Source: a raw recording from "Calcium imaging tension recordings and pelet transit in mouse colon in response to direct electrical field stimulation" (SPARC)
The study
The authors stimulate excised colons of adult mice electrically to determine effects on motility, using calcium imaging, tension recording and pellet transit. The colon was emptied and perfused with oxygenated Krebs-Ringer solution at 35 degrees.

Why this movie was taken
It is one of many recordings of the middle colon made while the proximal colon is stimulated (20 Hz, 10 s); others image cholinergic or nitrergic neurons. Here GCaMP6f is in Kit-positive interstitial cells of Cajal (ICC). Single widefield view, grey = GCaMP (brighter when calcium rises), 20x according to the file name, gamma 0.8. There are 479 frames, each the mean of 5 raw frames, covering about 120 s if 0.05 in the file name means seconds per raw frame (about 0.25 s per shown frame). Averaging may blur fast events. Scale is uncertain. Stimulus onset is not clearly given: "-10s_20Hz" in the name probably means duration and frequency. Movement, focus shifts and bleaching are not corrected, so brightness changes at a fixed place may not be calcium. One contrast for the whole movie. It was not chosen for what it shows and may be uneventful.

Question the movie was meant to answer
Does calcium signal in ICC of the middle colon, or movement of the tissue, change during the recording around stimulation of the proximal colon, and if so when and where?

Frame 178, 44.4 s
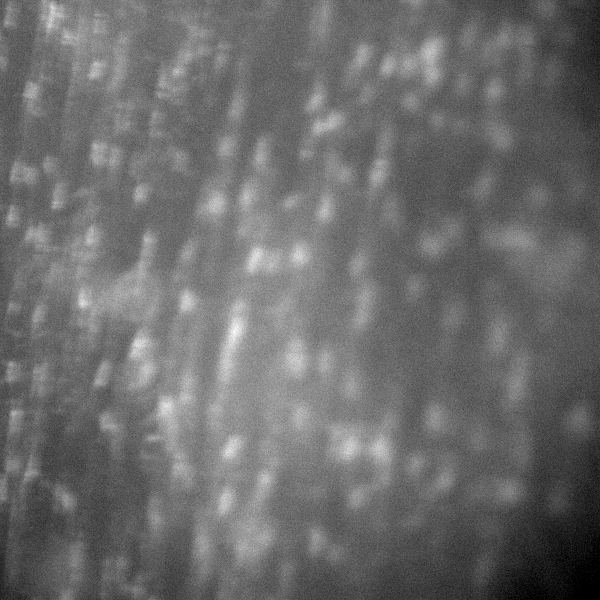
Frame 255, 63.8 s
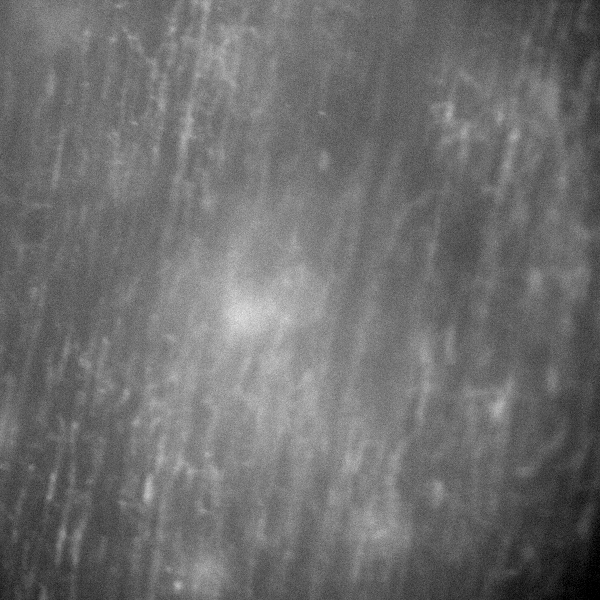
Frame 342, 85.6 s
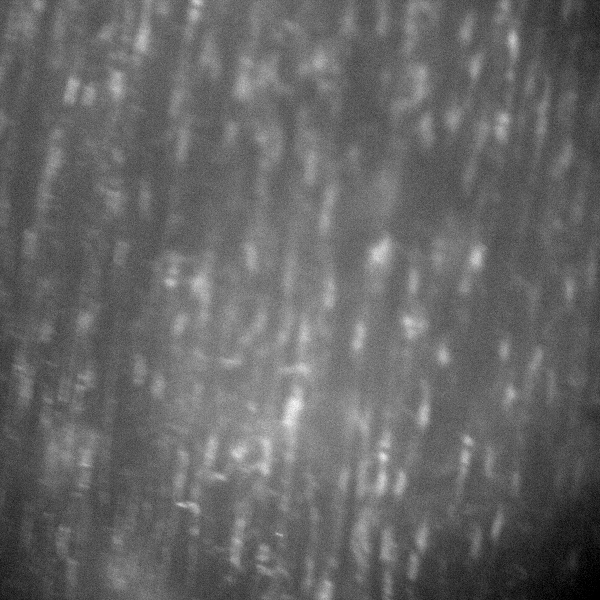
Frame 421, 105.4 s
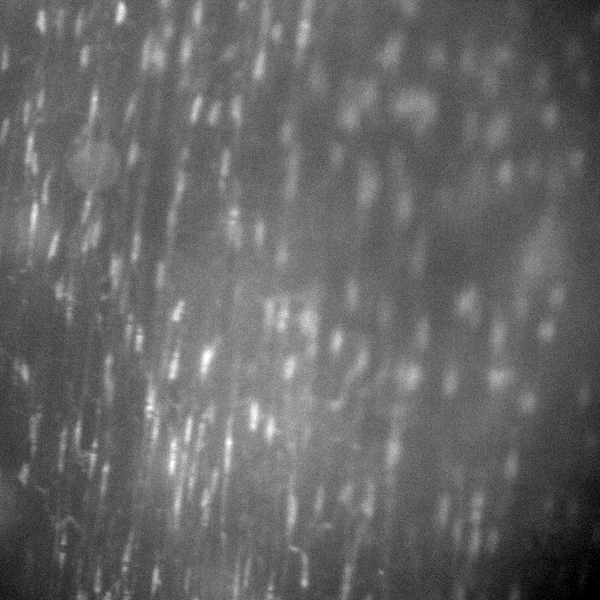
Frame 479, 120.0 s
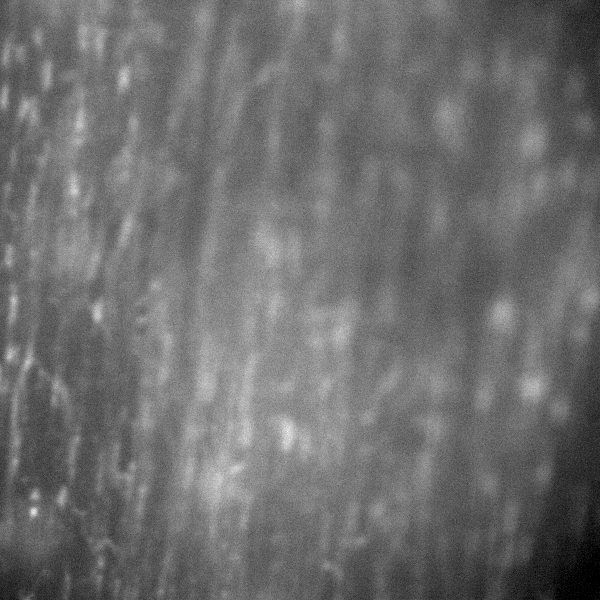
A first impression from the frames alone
The ICC network loses its shared rhythm and shared silence for about 16 s, long after the probable stimulus, then resynchronises abruptly. Seen: full waves give way at about 68 s to small overlapping rises, with a third to a half of cells lit even at the quietest moments (71.8, 75.3, 78.8, 82.1 s). A silence common to all cells returns at 84.6 s and a full wave fills the field by 85.6 s. Companion recordings (summary) suggest stimulation ran from about 30 to 40 s. The breakup would then begin almost 30 s after it ended, and a second ICC recording shows a similar disorganised period. Inference: slow modulation of coupling or excitability (lingering transmitter, stretch, a changed pacemaker) fragments the waves while cells stay active, so this is desynchronisation and not inhibition. Alternatives: better focus exposes resting GCaMP signal, calcium sits on a tonic plateau, or the wall presents a different patch of network.

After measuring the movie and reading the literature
Gut pacemaker cells briefly fall out of step
In one mouse colon, about 70 tracked pacemaker cells that normally light up together rose and fell at more scattered times for several seconds while the wall was settling after a large movement, and then lined up again.

Interstitial cells of Cajal in this colon normally light together, in waves every 4.5 s or so, with a shared dark interval between. The first reader saw this order fail at 68-84 s. Three limits come first: I did not test each cell for rhythm against a null, I ran no focus null, and no cell could be followed before 64 s.

Within those limits, loss of shared timing is real in this one event. After registering the tissue and tracking 70 cells, phase agreement is 0.60 at 67-71 s, 0.40 at 74-79 s and 0.83-0.89 after 86 s; pairwise correlation falls to 0.18 and returns to 0.85. Near neighbours scatter too, and one plane wave does not explain it. 68 of 70 cells change brightness in both epochs, so the network is not silent; regular rhythm in each cell is not shown.

The description needs narrowing. Shared darkness persists to about 71 s, synchrony is reduced rather than abolished, and recovery takes about 5 s. Registered blocks are clearly disordered only at 72-76 s (0.38), reaching 0.65 and 0.78 afterwards. Intervals were already shorter from about 57 s.

Could the recording produce this? All 479 frames were kept. Averaging five raw frames (0.25 s) blurs moving frames but is short beside a cycle of over 3 s; gamma is monotonic. Motion matters more: late waves shrunk and dragged along the breakup path score 0.75-0.85 against 0.24 observed. That covers 72-76 s, not clearly 80-84 s. Focus inflates the lit fraction at 76-84 s, although sharp cells do dim by frame 338. Widefield projection could overlay two layers out of step.

A second ICC movie partly repeats it: synchrony is low at 46-64 s and high afterwards in blocks, but its lead-in is also low by this measure, and its cells recover only to 0.52. A third moves without a clear breakup.

The background brightens from 58 s, then decays while the wall slides. Timing in neuron movies and a paper with matching methods suggest a late phase of an evoked contraction, not a quiet period long after it. That link is inferred; the cause is untested.

Nearest known is PMC7806270, where entrained colonic ICC lose tightness in low calcium. What is left as new is a drug-free loss and recovery within seconds. The matching paper shows ICC only at rest in the passages read. I rate this a new case of a known kind, from one clear event. Unstimulated and fixed-length recordings would decide.

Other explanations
(a) Motion: late waves scaled to 40% and 25% and moved along the breakup path give block K 0.85 and 0.75 (amplitude 5.1 and 3.7), against 0.24 seen at 72-76 s (amplitude 4.1). So motion alone does lower K, and 80-84.5 s (0.58 fixed, 0.78 registered) is not clearly beyond it. The null used rigid shifts of one epoch, without deformation or focus change. About 15% as main cause.
(b) Focus: no focus null was run. Sharp frames 309-337 inflate the lit fraction; the same sharp cells dim by frames 336-338, which argues against static resting GCaMP. Frame-to-frame refocusing could still distort phases. About 10%.
(c) Tonic plateau: cell troughs rise from about 5 to 13.7 units. A contributor; may coexist with scatter.
(d) Different patch: same cells followed from 65 s. About 3% after 65 s; not excluded relative to the lead-in.
(e) One coherent travelling wave: plane fit raises K only from 0.40-0.43 to 0.48-0.50. Rotors or several sources not tested.
(f) Two ICC depth layers out of step, overlaid by widefield: not excluded, about 15%.
(g) Spontaneous waxing and waning: none seen in 2 lead-ins of about 38 s, but no unstimulated control; about 25%.

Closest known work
Nearest opened: PMC7806270 (passages). Mouse proximal-colon submucosal ICC fire entrained propagating clusters, which lose tightness when external calcium is lowered to 1 mM. Same: entrained colonic ICC becoming discoordinated. Left as new: a transient loss and recovery within seconds, without an added drug, during wall movement in a stimulated middle colon. PMC11937701 (passages): matching preparation and stimulus; ICC shown only at rest in what I read. PMC7494877 (passages): ICC-driven small-intestinal contractions desynchronise where coupling is low, in lidocaine; contraction maps and a model, not cells. PMC4565569 (opened): abstract; NO through ICC guanylyl cyclase makes proximal-colon contractions irregular; no cell imaging. Not opened (abstract starts only): PMC6416298, nitrergic suppression of colonic ICC calcium; PMC4740389 and PMC8675931, coupled-oscillator models; PMC5889480, small-intestinal ICC.

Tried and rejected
First ROI set with global registration only: K 0.46 (70-84 s), 0.40 (86-100 s), 0.40 (100-118 s), so no loss of synchrony. It failed to find the synchrony plainly visible late in the movie, so it was replaced by per-cell tracking, which does (K 0.83-0.89). One registration script failed. Block K in 21_0210 fluctuates before any event and was not used for the claim. Cells could not be followed before frame 257 because of large displacement. Not run: per-cell rhythm test, focus null, moving-tissue null in 22_0518, plane-wave correction of its lead-in blocks. Cannot be run: unstimulated control, blockers, fixed length, exact stimulus time.

